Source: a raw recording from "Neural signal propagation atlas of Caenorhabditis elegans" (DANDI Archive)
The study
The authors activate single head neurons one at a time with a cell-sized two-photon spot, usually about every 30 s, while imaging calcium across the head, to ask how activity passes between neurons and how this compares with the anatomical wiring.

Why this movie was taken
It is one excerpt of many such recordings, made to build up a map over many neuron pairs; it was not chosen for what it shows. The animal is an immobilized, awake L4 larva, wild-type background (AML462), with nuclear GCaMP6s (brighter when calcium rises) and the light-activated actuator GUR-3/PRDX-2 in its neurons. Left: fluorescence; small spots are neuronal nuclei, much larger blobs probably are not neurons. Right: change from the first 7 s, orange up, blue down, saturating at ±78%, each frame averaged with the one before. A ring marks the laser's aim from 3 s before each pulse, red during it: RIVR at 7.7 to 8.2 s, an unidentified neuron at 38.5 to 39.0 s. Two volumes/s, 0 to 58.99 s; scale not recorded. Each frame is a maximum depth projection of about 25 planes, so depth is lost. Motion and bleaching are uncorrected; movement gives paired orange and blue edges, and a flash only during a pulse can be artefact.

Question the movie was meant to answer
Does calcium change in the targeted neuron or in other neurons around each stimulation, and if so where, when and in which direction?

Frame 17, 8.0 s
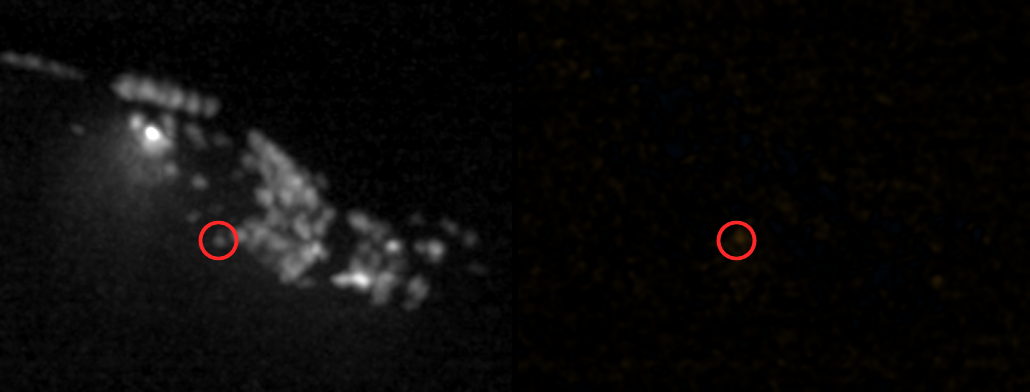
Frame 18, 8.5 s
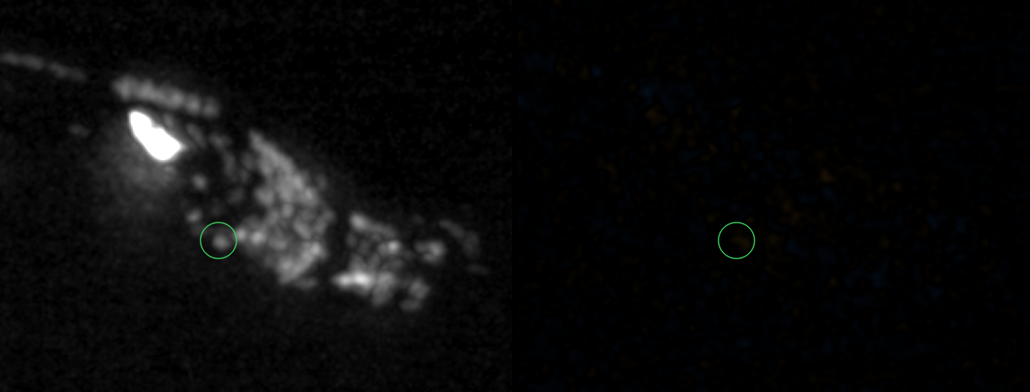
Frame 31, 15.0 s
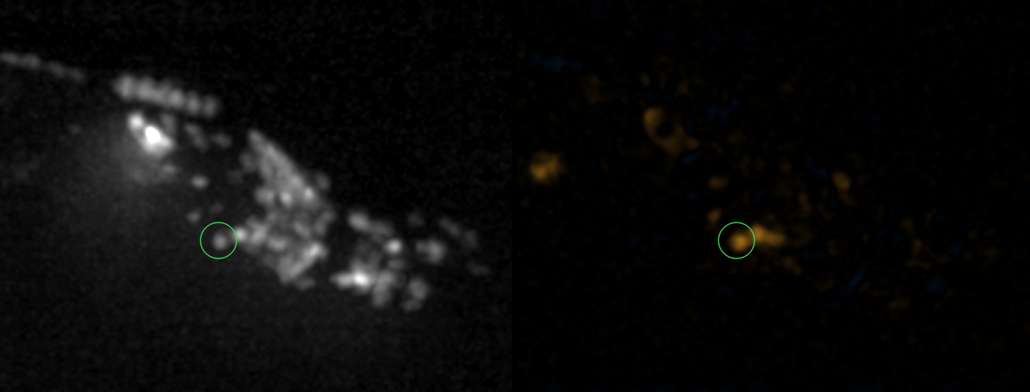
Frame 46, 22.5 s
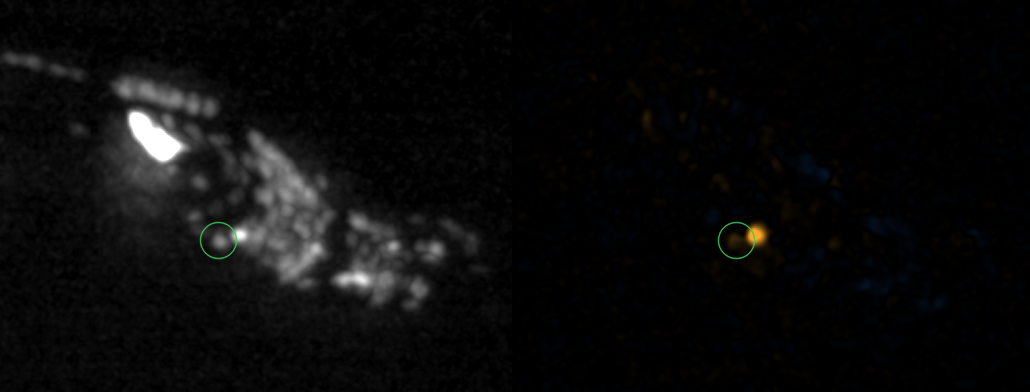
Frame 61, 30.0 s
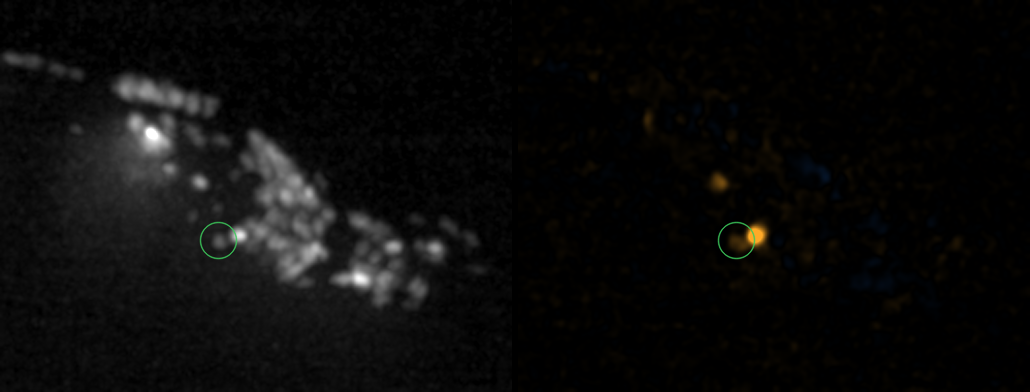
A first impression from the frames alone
Three neighbouring neurons rise in reverse order of distance from the target, with RIVR last. Seen: after the 7.7-8.2 s pulse the farther anterior neuron is raised by 9.5-10 s, the neighbour from about 12 s and RIVR from about 13 s; all outlast the laser. Known: a directly driven cell is expected to respond first or alongside its followers, unless its nuclear signal is slow or its activation weak. Inference: RIVR may transmit below the nuclear GCaMP6s threshold and receive late feedback, the beam may have driven another cell above or below it, or a local group may have been spontaneously active. If reproducible, ranking pairs by nuclear onset would misstate the direction of signal flow.

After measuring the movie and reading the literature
The stimulated worm neuron probably did not respond last
In one laser stimulation of one worm neuron, the target probably began to brighten before its nearest neighbour rather than last, although a second, farther neighbour rose faster than the target and may have started first.

The tests that would decide cause cannot be run: there is one RIVR pulse, no sham, no depth and no red reference. What follows is timing in three nuclei after 1 of 1 pulse.

After 7.7-8.2 s, RIVR, the cell touching it and the next one along brightened and stayed bright well past the laser. Drift in the plane is under 0.4 px. A fourth nucleus also moved slightly, so the group is not exclusive.

The reader's order was far, near, RIVR. Far before near holds by every measure. Far before RIVR is likely: far reaches half its peak at 9.5 s against 14.0 s, crosses threshold a second sooner, and is larger at 8.4-10.6 s. Only ramp-fit onset cannot separate them (8.1 and 8.5 s). A smaller, slower rise from a dim nucleus would also look later, so this does not prove far started first.

RIVR last probably does not hold. RIVR is the dimmest of the three and flickers by 13.6%, in step with distant nuclei. With two to four shared components removed it starts at 8.0-9.0 s and near at 10.0-10.25 s; RIVR is first in 95% of resamples and by half-max in all. To check the correction, I added known rises to 23 dim or noisy nuclei: a true 12.5 s onset never came out before 10 s (0 of 23), so the correction does not invent an early start for a truly late cell. It is less sure about small gaps: a true 10 s onset came out by 9 s in 9-13% with two or three components. Against this, with one component (2 of 8 settings) RIVR falls after near, at about 12 s, and uncorrected data cannot say.

Could the processing have made the picture? Projection merges depths, so bleed between cells and an off-plane driven cell remain possible; sweeps alternate in brightness; each displayed change frame is averaged with the one before; the display saturates at +/-78%. Together with flicker these can hide a small early rise in RIVR. They do not create the lasting rises. A 59 s excerpt gives only 7 s of baseline.

In 5 other movies, with other targets, some other nucleus crosses threshold at least 1 s before the target in 2 (RMDVR, RIH) and not in 3; these may be spontaneous. A late target is therefore not peculiar to RIVR, but no general rule is claimed.

In the passages read, the source paper takes direction from the stimulated cell and does not rank nuclear onsets, so the feared misdirection does not follow. Effects on its kernels are untested. Causation by the laser and any link between the cells are inferred.

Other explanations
1. Far truly leads RIVR, about 25%. For: half-max, threshold and early amplitude all put far first. Against: ramp-fit onsets overlap; a smaller, slower rise in a dimmer nucleus crosses any level later even if it starts together.
2. Beam directly drove far or a cell above or below RIVR, about 15%. For: depth lost; far is fast and early, as a driven cell might be. Against: laser-volume excess at RIVR and not at far or near; the paper reports no activation with a 4 um axial offset in its test. Needs z.
3. Spontaneous activity, about 20%. For: one trial, no sham; steps over 12% occur in 1.4% of quiet nucleus-times; a fourth nucleus also moved. Against: at the pulse the two largest of 45 steps are far (+20%) and RIVR (+14%).
4. RIVR truly late, about 20%. For: one-component correction (11.75-12 s), uncorrected best fit 11-12 s. Against: 0 of 23 injected late onsets looked early.
5. Drift or bleaching as cause of the rises: shift below 0.4 px; bleaching lowers signal.
Rivals overlap; they do not sum to one.

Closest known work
Nearest opened: PMC10632145 (passages). Same: these data, multi-cell responses to single-cell stimulation, variable autoresponse. Differs: no onset order for this trio in the passages read. What is left as new: only that, in one pulse, an unidentified cell rose faster than the target; one trial cannot establish it.
PMC11228852 (opened, passages; TWISP): same strain, AIYL stimulation evokes AIYL, AIMR and AIML; says GUR-3 transients rise and fall like odour-evoked ones. Nothing found on target-last order.
PMC11326294 (opened, RIV passages): RIV, SMDV and RMDV are active in turns; spontaneous, while our neighbours are unidentified.
PMC10017105 (not opened, abstract only): pitfalls of Granger causality on calcium traces.

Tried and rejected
Uncorrected fits and one-component correction: RIVR fitted at 11-12 s, reported as counter-evidence. Right-panel colour decoding: ring contaminates the near ROI at 8.0 s and each frame is averaged with the previous one, so not used for timing. First script crashed after RIVR. False nuclei on the ring in M1 excluded. My first version stated that RIVR and far rose together; half-max and early size speak against that, so it is withdrawn. Literature searches 23, 33, 34 found no direct match.
Tests needed that cannot be run here: repeat and sham RIVR pulses, 3D traces with a red reference, z of the beam, identity of the neighbours.

